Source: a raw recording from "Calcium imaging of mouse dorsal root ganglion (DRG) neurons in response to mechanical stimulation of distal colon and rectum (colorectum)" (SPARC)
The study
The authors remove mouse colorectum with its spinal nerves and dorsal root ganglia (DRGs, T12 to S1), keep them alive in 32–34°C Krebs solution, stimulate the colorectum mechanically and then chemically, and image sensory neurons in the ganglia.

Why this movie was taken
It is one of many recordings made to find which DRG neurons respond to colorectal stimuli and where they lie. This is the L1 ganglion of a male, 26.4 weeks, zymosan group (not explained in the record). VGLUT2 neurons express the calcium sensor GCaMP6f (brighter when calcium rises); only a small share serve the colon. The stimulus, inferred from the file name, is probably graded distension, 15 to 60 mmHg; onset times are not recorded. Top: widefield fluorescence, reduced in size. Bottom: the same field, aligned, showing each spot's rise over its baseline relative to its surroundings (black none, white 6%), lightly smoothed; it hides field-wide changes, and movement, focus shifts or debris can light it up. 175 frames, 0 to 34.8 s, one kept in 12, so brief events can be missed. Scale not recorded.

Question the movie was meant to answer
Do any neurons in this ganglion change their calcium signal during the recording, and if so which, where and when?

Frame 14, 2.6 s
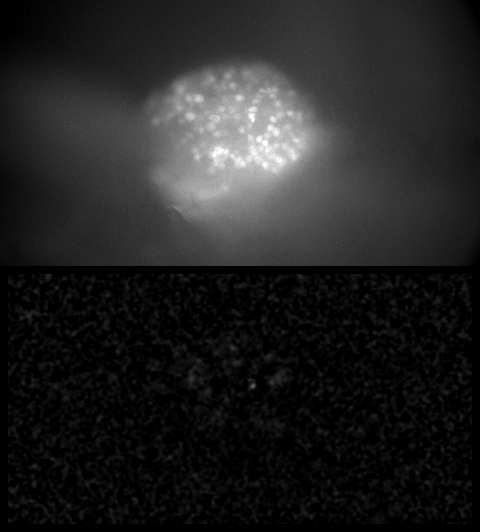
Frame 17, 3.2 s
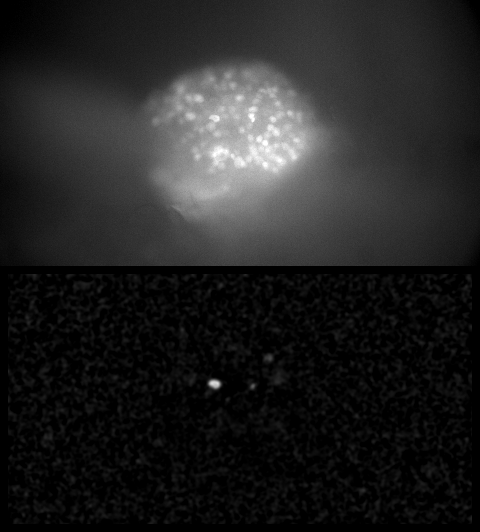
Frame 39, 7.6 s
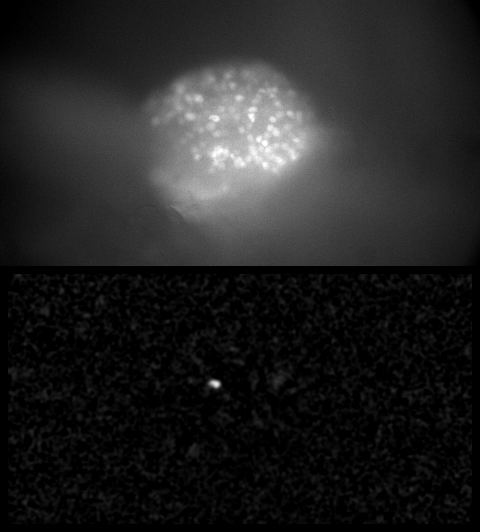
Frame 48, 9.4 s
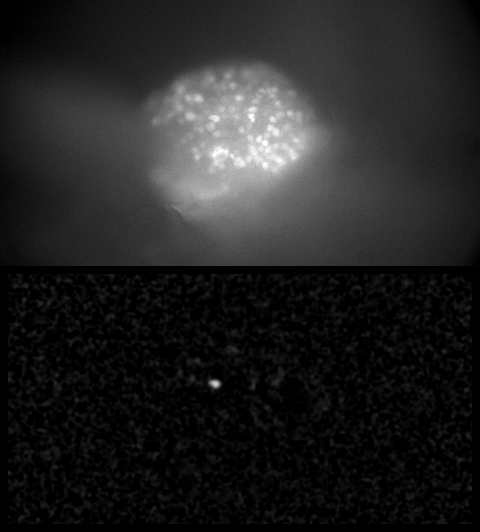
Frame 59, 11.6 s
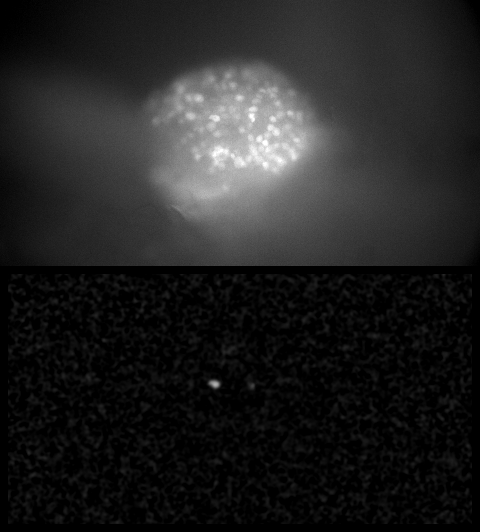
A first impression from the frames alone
One neuron holds high somatic calcium for over thirty seconds after a single rise. Seen: the soma creeps up from about 1 s, climbs steeply after 2.2 s, peaks near 3.4 s, and by the notes' fluorescence readings still holds about 60% of its gain at the end, levelling off instead of returning to rest. Its disappearance from the baseline comparison near 24 s is a reference effect. Known: GCaMP6f in similar DRG somata usually returns to baseline within 1 to 2 s of a spike (PMC6513768). Inference: persistent firing, mitochondrial or store release, or a depolarised or failing cell. A partial decay to a new level suggests a switch between two calcium states more than a simple slow tail.

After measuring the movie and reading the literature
One sensory neuron's calcium stays high after rising
In a mouse sensory ganglion one nerve cell of 75 measured brightened with calcium within about two seconds, apparently before the gut was stretched, and more than half of that rise was still there half a minute later, though it was still falling and had not been shown to settle at a new level.

What is missing comes first: no spikes, voltage, pressure or drug test exists here, so cause and mechanism are untested.

One soma of 75 measured in this L1 ganglion, almost invisible at rest, fills with calcium in about two seconds; no other rises in the first four seconds. It peaks at 3.4 s and keeps 53-58% of its gain at 34.8 s. The first reader's long hold is therefore real. Movement during the rise is 0.08 pixel, bright somata lose a median of 1% of contrast over the movie, and the rim brightens before the core. Keeping one frame in 12 cannot create a half-minute hold in the raw panel, and these measurements do not use the processed panel, whose rolling reference hides the cell late. Decimation can hide spikes, and one widefield plane cannot fully separate stacked cells.

The claim of a new stable level is not supported. The signal still loses 0.6 levels per second at the end. Two exponentials to rest, 2.4 and 64 s, fit better than one exponential to a plateau. Against this, a plateau beats a single exponential from 6 s and ties later, and a two-exponential fit tolerates a plateau of 11 levels. That plateau vanishes when the movement period is left out. With half a time constant recorded, the end level is open.

Timing changes the meaning. The paper used four 5-s steps. The first tissue movement comes at 6.0 s here and at 4.8-6.4 s in five of five distension movies, after this cell has peaked. It shows no clear step response later, apart from a bump of 1-2 levels at 28-30 s during the largest movement. Inference: the event is probably not distension-evoked and could be counted wrongly as a responder. Lamp onset is not excluded.

A slow sensor is unlikely: recovery is usually 1-2 s, and one other soma here falls in about 3 s, though during movement. Slow clearance of one large load is my first choice. Continued firing is a serious rival, because spikes merge at 8 Hz and this cell's frame-to-frame noise is at the 96th percentile. A failing cell is the third.

None of five other movies repeats it. T13 has a partial parallel: 93-94% held for ten seconds beside a saturated neighbour, during distension. The automatic screen missed that cell, so absence elsewhere is not proof.

Slow decay after long spike trains (PMC6709205) and veratridine is known. New here is one apparently unprovoked case. The source text read does not describe it. Full-rate data, a longer recording and sodium-channel block would decide.

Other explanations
1. Continued, slowly waning firing (about 30%). FOR: at 8 Hz single spikes merge into a raised level in this preparation (PMC6513768); noise at the 96th percentile of 75 somata. AGAINST: no visible bursts or pauses; noise also rises with brightness (r 0.40 across somata), and in a larger aperture it is 0.63 against 0.50-0.63. Not decidable at 5 frames/s.
2. Failing or depolarised cell with poor calcium extrusion (about 20%). FOR: accelerating unprovoked rise, no clear response to later steps, ex vivo tissue. AGAINST: calcium is falling steadily and the outline looks unchanged. No viability test.
3. Two stable calcium states, the first reader's idea (about 5%). FOR: plateau beats one exponential from 6 s; a residual plateau of 11 levels is allowed in a two-exponential fit, BIC only 3 worse. AGAINST: no levelling; plateau depends on fit window and goes to 0 without the movement period.
4. Focus, movement, bleaching or debris (under 3%). AGAINST: 0.08 pixel movement at the rise, 1 of 75 somata affected, rim-first filling.
Separate axis, the trigger. Distension: about 15-20%, against it the timing in a check. Lamp onset: untested; a T13 soma and an L1 shear soma also rise within about 0.5 s of file start, which fits it loosely; field brightness shows no lamp step and 74 of 75 somata here do not follow.

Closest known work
PMC6709205 (opened), nearest: GCaMP6s in DRG neurons ex vivo; more than 50 action potentials give transients with a plateau during decay or a changed rise, and SERCA block lengthens decay. Same: load-dependent slow clearance. Differs: parvalbumin cells, slower sensor, electrical stimulation. Left as new: one apparently unprovoked event in a VGLUT2 thoracolumbar soma with a roughly 60 s tail on a fast sensor.
PMC6513768 (opened): same laboratory, sensor and stimuli; usual recovery 1-2 s; spikes merge at 8 Hz. Differs: no half-minute tail in passages read.
PMC5364547 (opened): veratridine causes single-peak calcium rises decaying over 2-5 or 15-40 min. Same: slow tail. Differs: drug, culture.
PMC11017743 (opened): spontaneous DRG activity with GCaMP6s; lidocaine reveals the lower true baseline. Same: spike-driven raised level. Differs: in vivo, inflamed, slower sensor.
PMC10790314 (opened): chemically evoked vagal responses lasting about 9-15 s. Differs: vagal, drug-evoked.
PMC7991386 (opened): source paper.
Abstract only: PMC4118315, PMC11452489, leads for mechanism.

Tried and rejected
Plateau, single-exponential, power-law and linear fits: worse than two exponentials to rest over 4-35 s. Other background rings and unclipped pixels: same hold. Two adjacent cells: left, middle and right parts rise within about 0.3 s and decay alike (tau 58-65 s), so one cell is simplest, not proved. Step responses: none clear; late 1-2 level bump coincides with movement. Fast control as movement artefact: the fall survives peak tracking and a wider aperture, and 3 of 4 passive somata change by under 0.6 level; the fourth, 4 pixels away, falls 3.4 and may share light. Following the same soma: Lyr2 is another focal plane; the shear file is dated 20200515 and looks different. L5 step-like traces are movement. My earlier statement that noise matched silent cells is withdrawn in that form.

